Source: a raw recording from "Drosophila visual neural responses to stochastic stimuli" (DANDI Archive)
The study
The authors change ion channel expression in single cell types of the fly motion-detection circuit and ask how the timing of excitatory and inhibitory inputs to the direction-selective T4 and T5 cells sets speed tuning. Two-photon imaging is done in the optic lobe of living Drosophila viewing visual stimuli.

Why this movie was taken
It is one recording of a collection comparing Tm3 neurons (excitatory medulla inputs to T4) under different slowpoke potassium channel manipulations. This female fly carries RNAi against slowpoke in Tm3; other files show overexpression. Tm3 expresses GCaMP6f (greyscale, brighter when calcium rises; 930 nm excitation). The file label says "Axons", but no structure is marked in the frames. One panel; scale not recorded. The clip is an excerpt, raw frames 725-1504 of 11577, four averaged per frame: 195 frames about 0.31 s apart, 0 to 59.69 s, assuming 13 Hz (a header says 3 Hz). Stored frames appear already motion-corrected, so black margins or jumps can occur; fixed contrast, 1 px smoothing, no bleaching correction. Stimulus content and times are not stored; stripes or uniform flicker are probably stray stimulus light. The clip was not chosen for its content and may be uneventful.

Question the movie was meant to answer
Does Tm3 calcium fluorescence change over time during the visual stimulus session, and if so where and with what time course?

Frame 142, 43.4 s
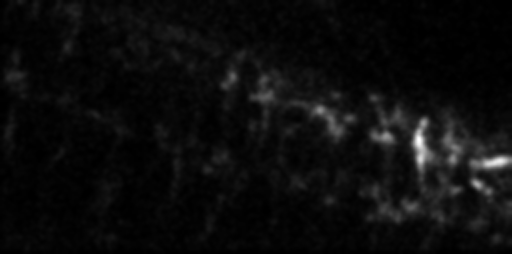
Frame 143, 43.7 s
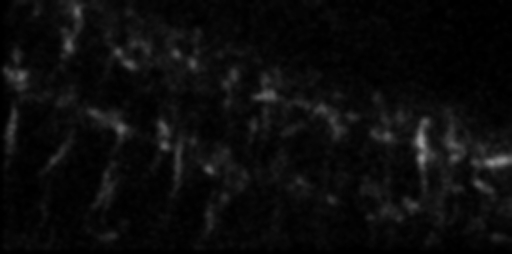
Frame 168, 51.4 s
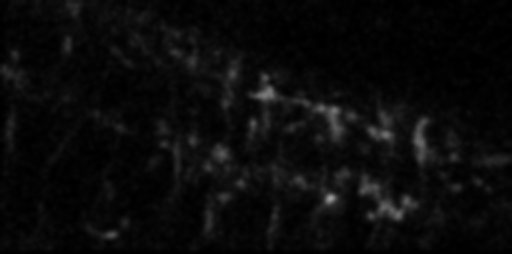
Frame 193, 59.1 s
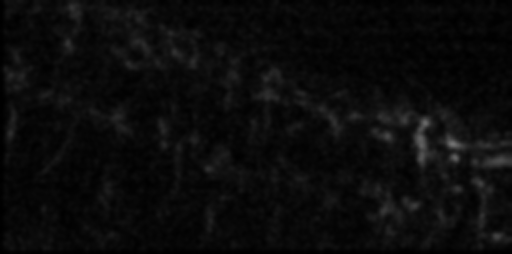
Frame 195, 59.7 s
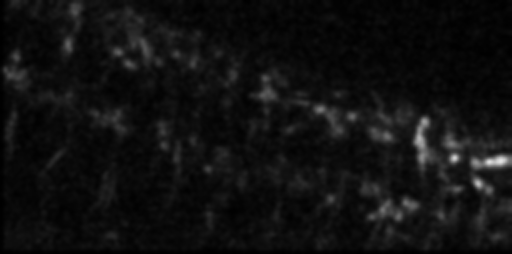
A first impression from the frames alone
The repeat breaks at 54.8 s, when background light steps up. Seen and noted: the far half fires at 54.8 to 55.1 s, but one cycle earlier (about 15.7 to 16.0 s) it stayed quiet. Edge columns stay raised at 56.0 and 57.8 s but were near rest at the matching 16.9 and 18.5 s. The broad onset at 59.7 s has no strong match near 20.6 s. The divergence starts in the frame where tissue-free background rises. Inference: a new stimulus block or background luminance probably began then, and the extra activity is its effect. The first cycle acts as an internal control.

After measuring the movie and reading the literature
Fly neurons flash when background light jumps
Once in this clip, about 55 seconds in, background light jumps, a repeating activity pattern stops and light-sensitive Tm3 neurons in at least half of the view flash briefly, as expected if a brighter visual stimulus came on, though no record of the stimulus is available to prove it.

The cause of this event cannot be tested here: no stimulus log, no full recording and no control fly with the same step. What can be tested is whether the event is real, and it is: one event in one fly.

Tm3 neurons carry light-increase signals from the medulla to T4. For most of the clip their activity repeats every 39.08 s (r = 0.944), as a repeated visual stimulus would make it do. The match is not perfect; mismatches reach about five SD at 51.4-54.2 s.

Between frames 178 and 179 (54.46 to 54.77 s) the repeat stops. Tissue-free background goes from 26 to 73 in one frame and stays high. The added light is near 40 units across the image. Row stripes dominate in 14 of the 17 later frames against 2 of 178 earlier, which suggests leaking display light; that is inference. Earlier background is partly clipped, so the step size is approximate.

The far half of the tissue changes in the same frame. After background subtraction it stands at 449 against 135 a cycle earlier, and returns to match by 56.3 s while the light stays. All 8 far-side strips exceed any earlier mismatch at once, and 13 of 16 strips do so one frame later; in 49 earlier frames no more than 3 strips ever passed z > 3. Uniform light cannot do this, since contrast inside the far half rises from 139 to 624.

The right third is different. It does not fire anew at the step (change -6); it was decaying from a burst and then stayed high, above twice rest for all 17 remaining frames. Much of the brightness elsewhere at 56-59 s is only stray light. A broad rise at 59.7 s has no background step, and small later background rises have little Tm3 effect.

Shifts of up to 1.3 px occur but lie within the earlier range. The edge pattern does change, so a small focus change is not excluded, although those structures had been bright before. Frame averaging limits timing but cannot make a lasting step.

The best reading is a new stimulus epoch with more light, about 88% likely; room or equipment light is the main rival. None of 5 other movies has a comparable upward step.

Biologically this is ordinary. PMC12672718 lists Tm3 among transient neurons, Mi1 shows a transient plus plateau to light onset, and stimulus light leaking into two-photon images is known. The source paper could not be opened. What remains is practical: a probable stimulus boundary near raw frame 1437 (725 + 4 x 178).

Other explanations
1. Light artefact only, no calcium change: about 1%. The added light is about 40 units everywhere, but far-half tissue rises about 310 after subtraction and decays while the light stays; bright-minus-dark contrast inside L goes 139 to 624. The artefact does account for the raised floor in L and M. 
2. Other light (room, equipment): about 8%. It could raise background and drive Tm3. It fits less well with the end of the programmed repeat and a new response at 59.7 s without a step, but it cannot be excluded without a log. 
3. Focus or lateral movement: about 2% as the whole cause. Per-frame shifts for frames 178-195 are 0-1.3 px over the whole image (up to 1.6 px in L), within the earlier range (median 0.63, maximum 3.58). Against me: rest-to-post pattern correlation falls to 0.90-0.92 and 0.84 at the edge, from 0.97-0.99. Structures newly prominent at the edge were brighter at some earlier time (bouton 2215 before vs 1116 after), so different active columns suffice; a small z change remains possible. 
4. Drift or adaptation between cycles: about 1%; the change takes one 0.31 s frame. 
5. slowpoke RNAi causes the lasting edge activity: an add-on, not an alternative; cannot be tested here.

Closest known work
Nearest opened: PMC12672718 (passages). It replots measured step responses and lists Tm3 among transient neurons. Same: cell type and a brief response to a luminance step. Differs: modelling paper, no slowpoke manipulation in the passages read, known stimulus. 
PMC13211874 (passages): Mi1 with GCaMP6f gives a transient and then a sustained plateau to full-field light onset; same form, different cell type. 
PMC10673857 (passages): Tm3 and other T4 inputs, expanding UV discs; same cell, different stimulus. 
PMC8371135 (passages): places Mi1 and Tm3 as central T4 inputs; no matching test. 
PMC7515906 (passages): stimulus light within the detector range creates an artefact in two-photon images; supports the stray-light reading. 
Not available: PMC4243710, PMC5108008, PMC7003801. Left as new: only the location of a probable stimulus boundary in this file.

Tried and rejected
Additive light alone; duplicated or spliced repeat (no identical frames); lateral motion; saturation (none in frames 179 and 195, at most 0.5% of pixels in the active frames checked); unsubtracted floors as evidence of activity (stray light in L and M). My first draft said shift was below 0.6 px: that was a mean, and single frames reach 1.3 px. It also let 'whole band fires' stand; the onset is in 8 of 16 strips beyond earlier mismatch. Processing: averaging four raw frames limits timing to 0.31 s but cannot create a step that lasts 17 frames; the single optical plane is not a projection; motion correction does not explain an offset in tissue-free pixels; fixed contrast clips the earlier dark background (24% of pixels), so its exact size is uncertain; the excerpt ends 5 s after the break and leaves one control cycle. Searches: checks.

